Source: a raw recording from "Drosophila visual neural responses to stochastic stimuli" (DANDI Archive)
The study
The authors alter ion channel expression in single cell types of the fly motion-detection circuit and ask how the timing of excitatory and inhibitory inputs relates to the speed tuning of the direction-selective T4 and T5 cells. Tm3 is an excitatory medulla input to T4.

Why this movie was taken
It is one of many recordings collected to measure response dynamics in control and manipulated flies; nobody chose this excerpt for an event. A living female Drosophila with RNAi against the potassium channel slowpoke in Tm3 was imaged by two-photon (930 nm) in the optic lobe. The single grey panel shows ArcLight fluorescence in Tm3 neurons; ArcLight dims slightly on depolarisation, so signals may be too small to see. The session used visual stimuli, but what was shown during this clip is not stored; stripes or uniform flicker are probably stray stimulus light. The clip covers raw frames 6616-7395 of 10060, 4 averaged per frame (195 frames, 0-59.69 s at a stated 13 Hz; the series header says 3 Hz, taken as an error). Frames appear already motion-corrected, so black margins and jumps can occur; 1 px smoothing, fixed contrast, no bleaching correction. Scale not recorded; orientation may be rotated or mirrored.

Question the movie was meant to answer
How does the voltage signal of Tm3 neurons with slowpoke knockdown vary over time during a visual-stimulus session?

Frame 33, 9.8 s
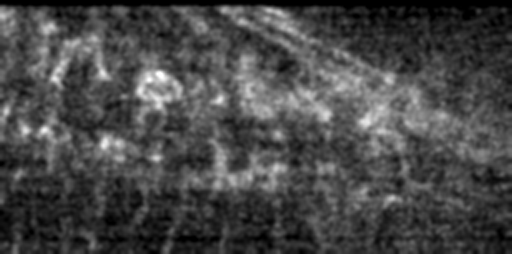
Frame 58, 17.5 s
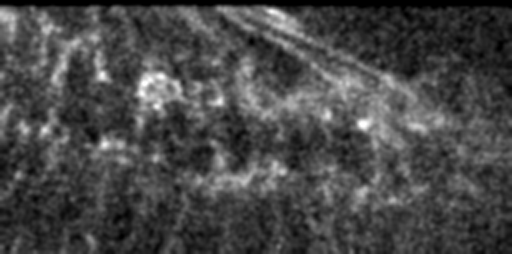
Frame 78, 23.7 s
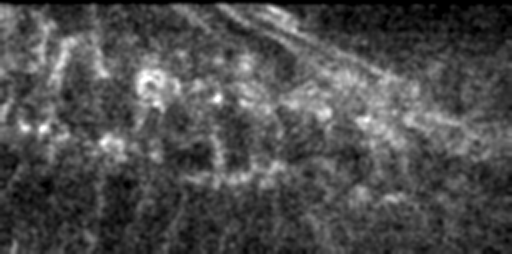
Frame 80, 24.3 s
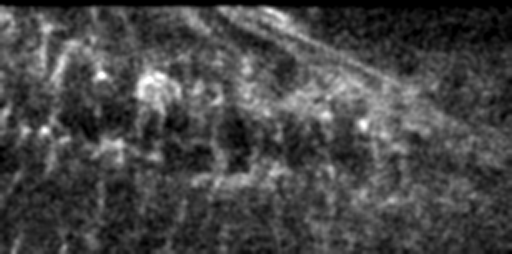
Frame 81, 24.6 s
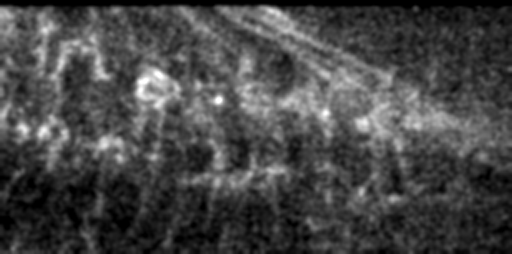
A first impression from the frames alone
Tm3 population dims briefly each time the irregular flicker stops, but not when it starts. Per the notes, pooled ArcLight falls within a frame when irregular stray light gives way to fine bands (about 8.6, 18.8, 28.6, 48.6 and 58.8 s; hardly at 38.7 s) and usually recovers in 1-1.5 s while the bands continue. The six flicker starts bring no dimming. ArcLight dims on depolarisation, so a shared transient depolarisation is the likeliest reading. An ON cell firing at the end of a flicker, without a visible rise in stray light, is unexpected. Guesses: a step to a mean level brighter than the last flicker values, release from contrast adaptation, or loss of inhibition (for example GABAergic or glutamatergic feedback) driven by the flicker. Slowpoke loss could enlarge or prolong such a rebound, but this clip has no control. A brief fall in laser power or detector gain at the switch would also scale with membrane brightness, so proportional dimming does not by itself prove voltage.

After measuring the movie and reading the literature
One fly's visual neurons dim when flicker stops
In one fly with a potassium channel reduced in a single visual cell type, the voltage-reporting glow of those cells fell by about 4-5% at six of six ends of irregular flicker and recovered in about two seconds, but whether this is a voltage change, and whether the missing channel matters, has not been tested.

Tm3 cells are medulla neurons that excite the ON motion detector T4. No voltage-insensitive marker, stimulus log, unaveraged recording or responsive control was available, so what follows shows a dimming, not its cause.

In this slowpoke-knockdown fly, stray light alternates between about 5 s of irregular flicker and 5 s of fine bands, probably steady grey, at equal mean level. Labelled membrane dims at 6 of 6 flicker stops, by 4.85 ± 0.95% in the first 0.8 s and 2.8 ± 0.7% in the next 0.7 s, relative to later grey; just before the stop it is not low (+0.8 ± 0.4%). The 38.5 s event is weakest. Flicker starts brighten by 1.7% on average.

The tissue is visually responsive with the sign expected of ArcLight in an ON cell: 21 rises in light within flicker dim it by 2.5 ± 0.7% in the same frame and 14 falls brighten it by 1.8 ± 0.75%. Patch recordings also find Tm3 to be an ON cell (PMC8891015). A brief depolarisation at the stop is therefore the likeliest meaning. Some of it is ordinary: flicker happened to end dark at 8.4 and 48.5 s, so grey was a brightening. But 18.4 and 28.5 s did not end dark, pre-switch light predicts dip size only weakly (r=0.33), and the dip outlasts the responses to light rises.

The step is so far a one-fly result. In the other testable knockdown fly, 15982451, early grey is also dimmer than late grey in 6 of 6 cycles, but it was as dim before the stop (-5.5 vs -4.7%), so only recovery is shared. Two control flies show no dip although an injected dip was read back correctly; they also show no response to light steps, so they say nothing about genotype.

Against voltage, the drop is proportional to label brightness, as a laser change would be; a first fit showed fine structure falling more than coarse, hinting at focus, while a simpler fit found no significant shift or blur.

Could the processing produce it? Four-frame averaging mixes flicker and grey only in the bin at the switch, not 0.8-1.5 s later; stray projector light is removed row by row; registration left no measurable shift. The 60 s excerpt limits it to six events, and a slow axial move remains possible.

The source paper and the likeliest contrast-adaptation paper were closed. What is left as new beyond PMC8891015 is a dimming that outlasts the end of flicker, in one fly.

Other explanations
1. Ordinary ON response to a dark-to-grey step as the whole account (about 20%). For: tissue has ON-sign responses; flicker ended dark at 8.4 s (about -6 grey-SD) and 48.5 s (-2.9 to -5.3), and bright at 38.5 s, the weakest dip. Against: 18.4 and 28.5 s dip without a dark end, pre-switch light is not consistently low (p=0.41), and the dip outlasts flicker responses.
2. Laser, detector or probe photochemistry effect (about 10%). For: proportional loss, regional difference only p=0.08. Against: no drop in two controls with the same alternating stimulus, where the injected dip was recovered.
3. Stimulus-locked focus or brain movement (about 10%). For: a check fine-structure loss and Laplacian term. Against: a check shift and blur terms not significant. A single plane cannot exclude a small axial move.
4. Chance: unlikely in this fly (6 of 6; rank 1 of 47 periods), but only six events. pH change is possible for a pHluorin-based probe, untested.

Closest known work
NEAREST OPENED: PMC8891015: patch recording of Tm3 in white noise, ON-sign voltage. Same cell and signal. Left as new: a population dimming that outlasts the end of flicker, in one knockdown fly.
PMC13211874 (opened): silencing GABAergic C2 enlarges and slows ON calcium responses in Mi1, a parallel T4 input; other cell, calcium, light flashes.
PMC11450186 (opened): luminance gain control in Tm1/Tm9; not Tm3, not flicker end.
PMC7003801 (not readable; title from a check's references): contrast adaptation in these circuits, the likeliest place for a match.
Other searches gave nothing closer; the search limit was reached.

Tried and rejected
CORRECTED: my first report said light rises within flicker are not followed by dimming. That read the trace wrongly; re-measured, rises dim the tissue in the same frame by 2.5 ± 0.7% (21 rises) and falls brighten it by 1.8 ± 0.75% (14 falls) in the main fly. This favours voltage and an ordinary ON share.
15982451 has the same signs but not significantly (-1.0 ± 1.0, 10 rises; +2.0 ± 1.2, 11 falls). Controls: no ON sign (rises +0.75 ± 0.56 and +0.09 ± 0.36; lag-0 r +0.02 and +0.20). In 15983132 the 0.8-1.5 s window brightens (+2.1 ± 0.8%, p=0.049).
Also: bright-minus-dark measure swings up to 15% from stray light, replaced. Identical flicker each trial: no (trial correlation -0.06). Kernel fitted on flicker follows grey-phase gain only partly (r=0.43, 0.52), not used as proof. In 15982451 another period fits slightly better than 10 s (R2 0.56 vs 0.52). Controls at any phase: deepest -0.96 and -1.11%.

